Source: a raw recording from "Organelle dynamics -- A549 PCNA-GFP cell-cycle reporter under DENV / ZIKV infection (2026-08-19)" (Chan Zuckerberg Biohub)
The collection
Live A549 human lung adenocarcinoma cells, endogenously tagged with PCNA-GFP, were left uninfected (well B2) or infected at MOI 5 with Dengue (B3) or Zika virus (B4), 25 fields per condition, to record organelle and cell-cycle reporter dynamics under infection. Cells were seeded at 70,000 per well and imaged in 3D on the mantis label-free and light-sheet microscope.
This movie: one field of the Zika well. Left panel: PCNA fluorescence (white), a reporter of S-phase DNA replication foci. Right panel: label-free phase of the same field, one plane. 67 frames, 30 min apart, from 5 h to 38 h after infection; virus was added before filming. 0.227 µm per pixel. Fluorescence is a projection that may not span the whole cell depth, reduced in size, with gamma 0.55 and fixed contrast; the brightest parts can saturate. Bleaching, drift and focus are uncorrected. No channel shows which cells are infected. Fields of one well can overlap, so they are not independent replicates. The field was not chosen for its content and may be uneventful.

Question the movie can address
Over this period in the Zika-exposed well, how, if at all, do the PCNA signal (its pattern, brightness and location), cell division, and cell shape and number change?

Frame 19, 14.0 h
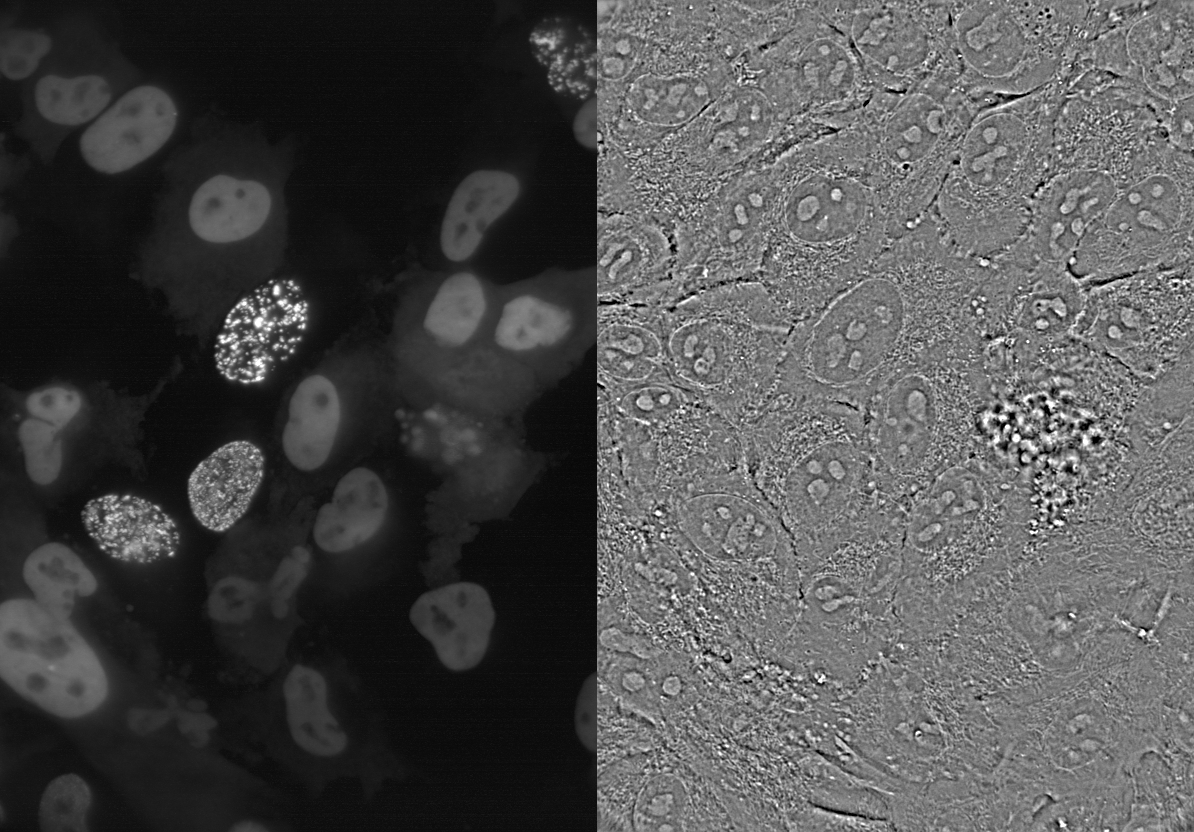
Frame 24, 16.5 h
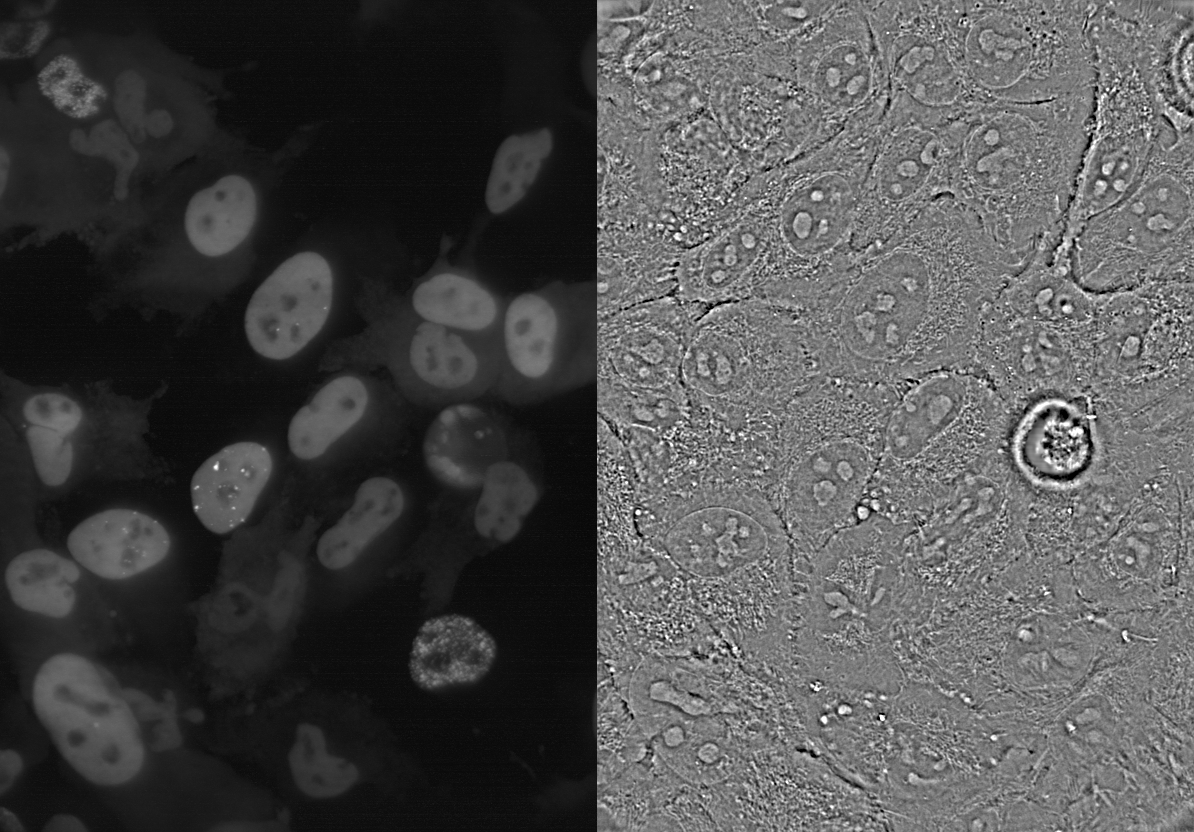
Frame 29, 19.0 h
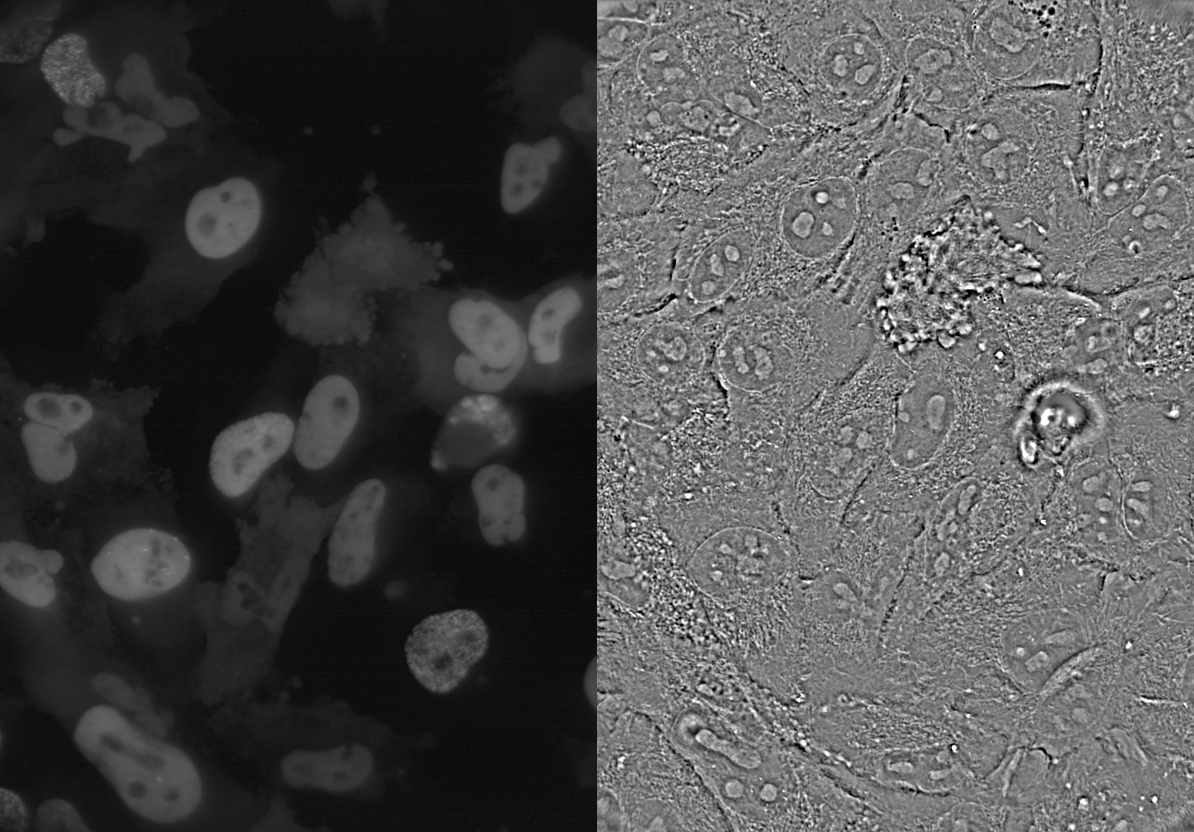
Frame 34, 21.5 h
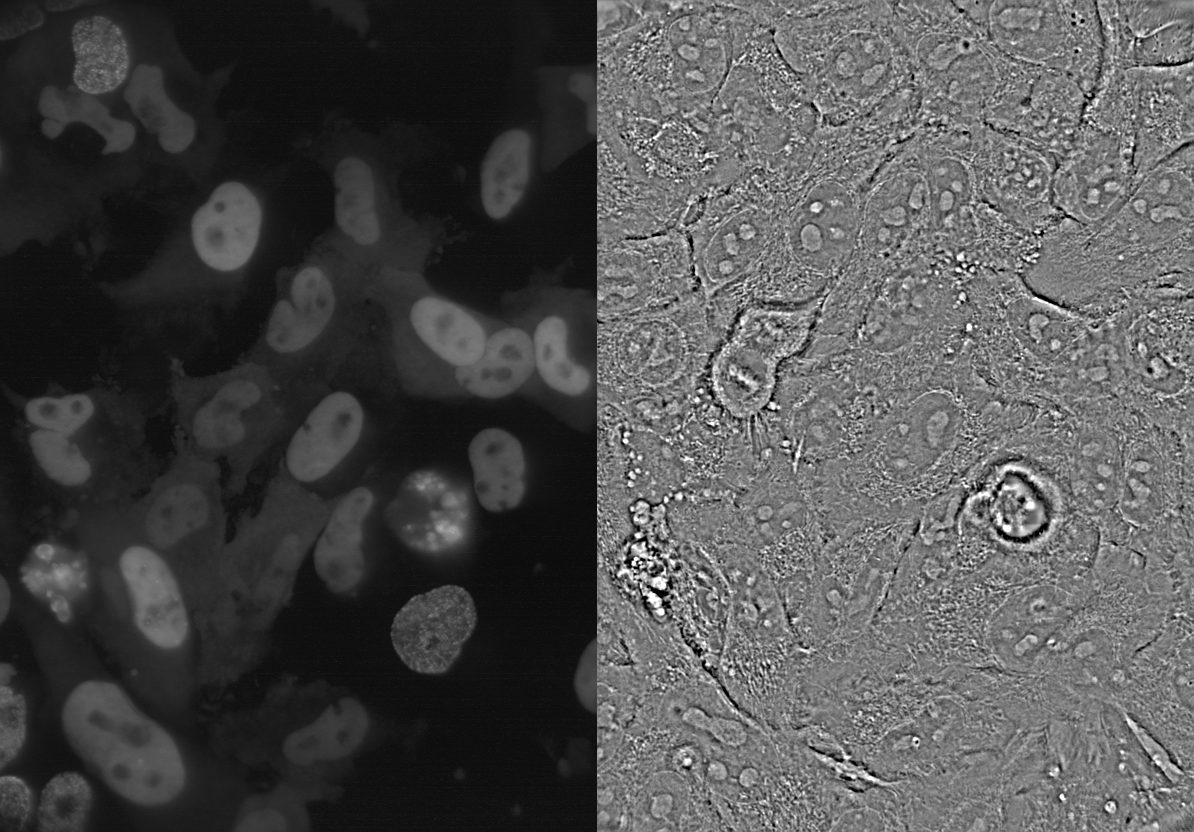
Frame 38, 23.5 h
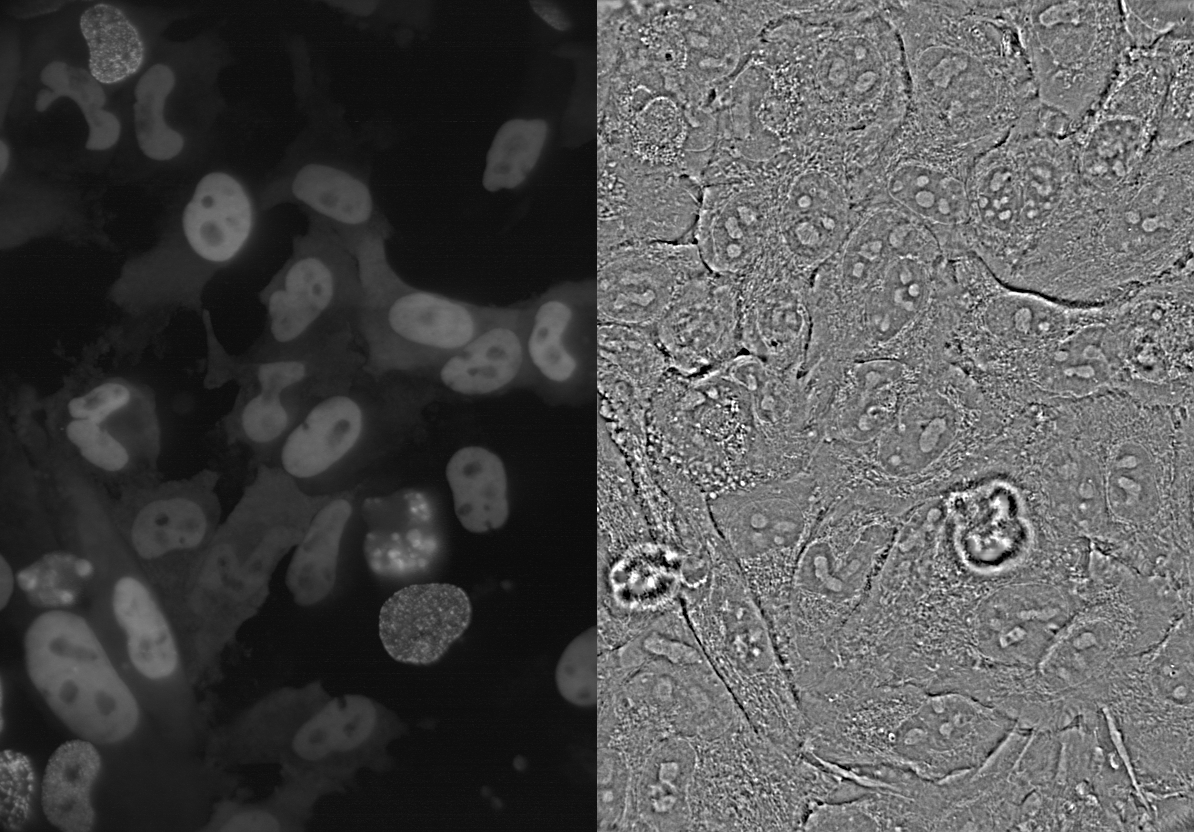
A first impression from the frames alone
A post-mitotic nucleus loses its PCNA contrast with the cytoplasm for about 10 h, partly regains it, then the cell dies. Seen: at 9.5-13 h the nuclear lobes hold more PCNA than the dark cytoplasm. By 14 h the cytoplasm is clearly brighter, and at 16-19 h the nucleus is as dim as or dimmer than the cytoplasm, with only a ring and a rod outlined. At about 25.5-28.5 h folded lobes again stand out above the cytoplasm. By 29.5 h the cell is blebbing and granular. Known: misshapen or micronucleated nuclei can rupture and spill soluble nuclear proteins, and can reseal. Inference: a long-lived envelope leak or import failure between the abnormal mitosis and apoptosis would give a physical route from misshaping to death, for example DNA damage or cytosolic DNA sensing. The notes record the shape but not this loss and return of compartmentation. An overlapping PCNA-positive neighbour could mimic the cytoplasmic rise.

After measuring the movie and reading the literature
A misshapen nucleus abruptly loses PCNA contrast
In one cell, about six hours after a three-way division, a lobed nucleus lost more than half of its PCNA contrast with the cytoplasm within 30 minutes, stayed low-contrast for about ten hours, partly regained it, and the cell then blebbed and rounded up.

What could not be shown comes first. This is one cell. The movie has no envelope marker, so a hole, its resealing and any role in death are untested. The test of signal conservation came out only partly in favour: at the step the nucleus loses 96k units and the cytoplasm inside a hand-drawn cell outline gains 46k, leaving the cell 13% lower; a looser mask had given 2%. The projection may not span the cell depth, so part of the nuclear dimming could be a height or thickness change.

The event itself is clear. A cell rounded at 7-7.5 h and split into three at 8 h. One daughter rebuilt a lobed nucleus and concentrated PCNA in it, nuclear-to-cytoplasmic ratio 2.8 rising to 5.6. Between 13.5 and 14.0 h the ratio fell to 2.1: nucleus 91 to 46, cytoplasm 16 to 22. The step survives spot jitter and different black points. Other nuclei did not dim alike (median 0.95, 16 nuclei); the cell was then bordered mostly by dark background, and nucleoli persisted. Neighbour overlap, bleaching and mitosis therefore do not explain the onset.

The first reader saw a real change but missed its abrupt start. The ratio sank to 1.6-1.8 by 20 h and 1.3 at 22.5 h, never below 1. It rose to about 2.2 at 24-25.5 h, fell again to 1.5 at 26 h, and reached 3.4-4.0 at 28-28.5 h before blebbing at 29.5 h. Neighbours touch the cell after 20.5 h, and the late rise is mostly cytoplasmic loss, so resealing is not shown.

The best explanation is interphase nuclear envelope rupture (about 65%), perhaps at the protruding lobe tip (inference). Shape alone is not sufficient: of four lobed post-mitotic nuclei followed here, three kept contrast for about 10 h. Death came 15.5 h after the step in a field with many deaths, and nothing here implicates the virus.

In five other movies, 0 of 33 one-step hits (4,383 links) was a comparable event. Simulated leaks were recovered in 119 of 150 trials, in ordinary nuclei only. A slow-leak scan failed to find the target itself and is uninformative.

The nearest paper opened is PMC4962089: sudden ruptures with recovery half-time near an hour, longer when severe or repeated, not lethal per se. Blebs forming within 12 h of mitosis and rupturing are also known, as are Zika-linked multipolar divisions with progeny death. What remains new is one unusually long example seen with endogenous PCNA after a three-way division. The record does not report it.

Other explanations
1. Regulated export or abrupt import failure through intact pores: same redistribution; 30-min abruptness disfavours it for onset, not for the slow tail. About 15%.
2. Nuclear thinning, tilt or a height change in a projection that may not span the cell: would explain part of the nuclear dimming and the missing signal in a check, not the simultaneous cytoplasmic rise. About 12%; may add to a leak.
3. Overlapping PCNA-positive neighbour: does not explain halved nuclear signal in an isolated cell; probably contributes after 20.5 h. About 3% for onset.
4. Focus, bleaching, display or saturation: other nuclei stable, nuclear values far from saturation (maximum 122 of 1000), robust to black point. About 3%.
5. Mitosis or cell-cycle dimming: no rounding, nucleoli persist. About 2%.
6. Late 'return' as retraction, nuclear compaction and departure of neighbour cytoplasm before apoptosis, not resealing: about 50%, because nuclear signal did not rise at 27.5-28 h.

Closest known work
Nearest, PMC4962089 (opened, passages): spontaneous interphase ruptures seen as sudden loss of a nuclear NLS reporter; recovery half-time 54 +/- 44 min, slower in severe or repeatedly ruptured nuclei; ruptures not lethal per se. Same: sudden loss, slow return. Differs: lamin A/C-deficient cells, NLS reporter, shorter deficit. Left as new: one example with endogenous PCNA, about 10 h low contrast, after a three-way division.
PMC13761373 (opened): nuclear blebs usually form within 12 h after mitosis and lead to multiple ruptures; repair about 10 min. Same: timing and a protruding lobe. Differs: duration, cell death.
PMC5180086 (opened): Zika-infected neural progenitors show multipolar mitoses and progeny death. Same: abnormal division then daughter death. Differs: cell type, no leakage in passages read.
Abstracts only: PMC5303270 (Zika, centriolar foci, spindle positioning), PMC10933478 and PMC10329659 (rupture reporter screen, cell-dependent repair).

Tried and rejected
Automatic tracking of the target: from 14 h it often catches only part of the nucleus, so hand spots were used. First spots on the elongated neighbour fell on nucleoli or edges (76-112) and were replaced by segmented values. Looser cell mask replaced by polygons, which weakened the conservation claim. Four-frame slow-leak scan failed its own positive control. Infected versus uninfected frequency was not compared: one event, infection state unknown. Searches for PCNA as a rupture reporter and for Zika with nuclear-envelope leakage found no match.

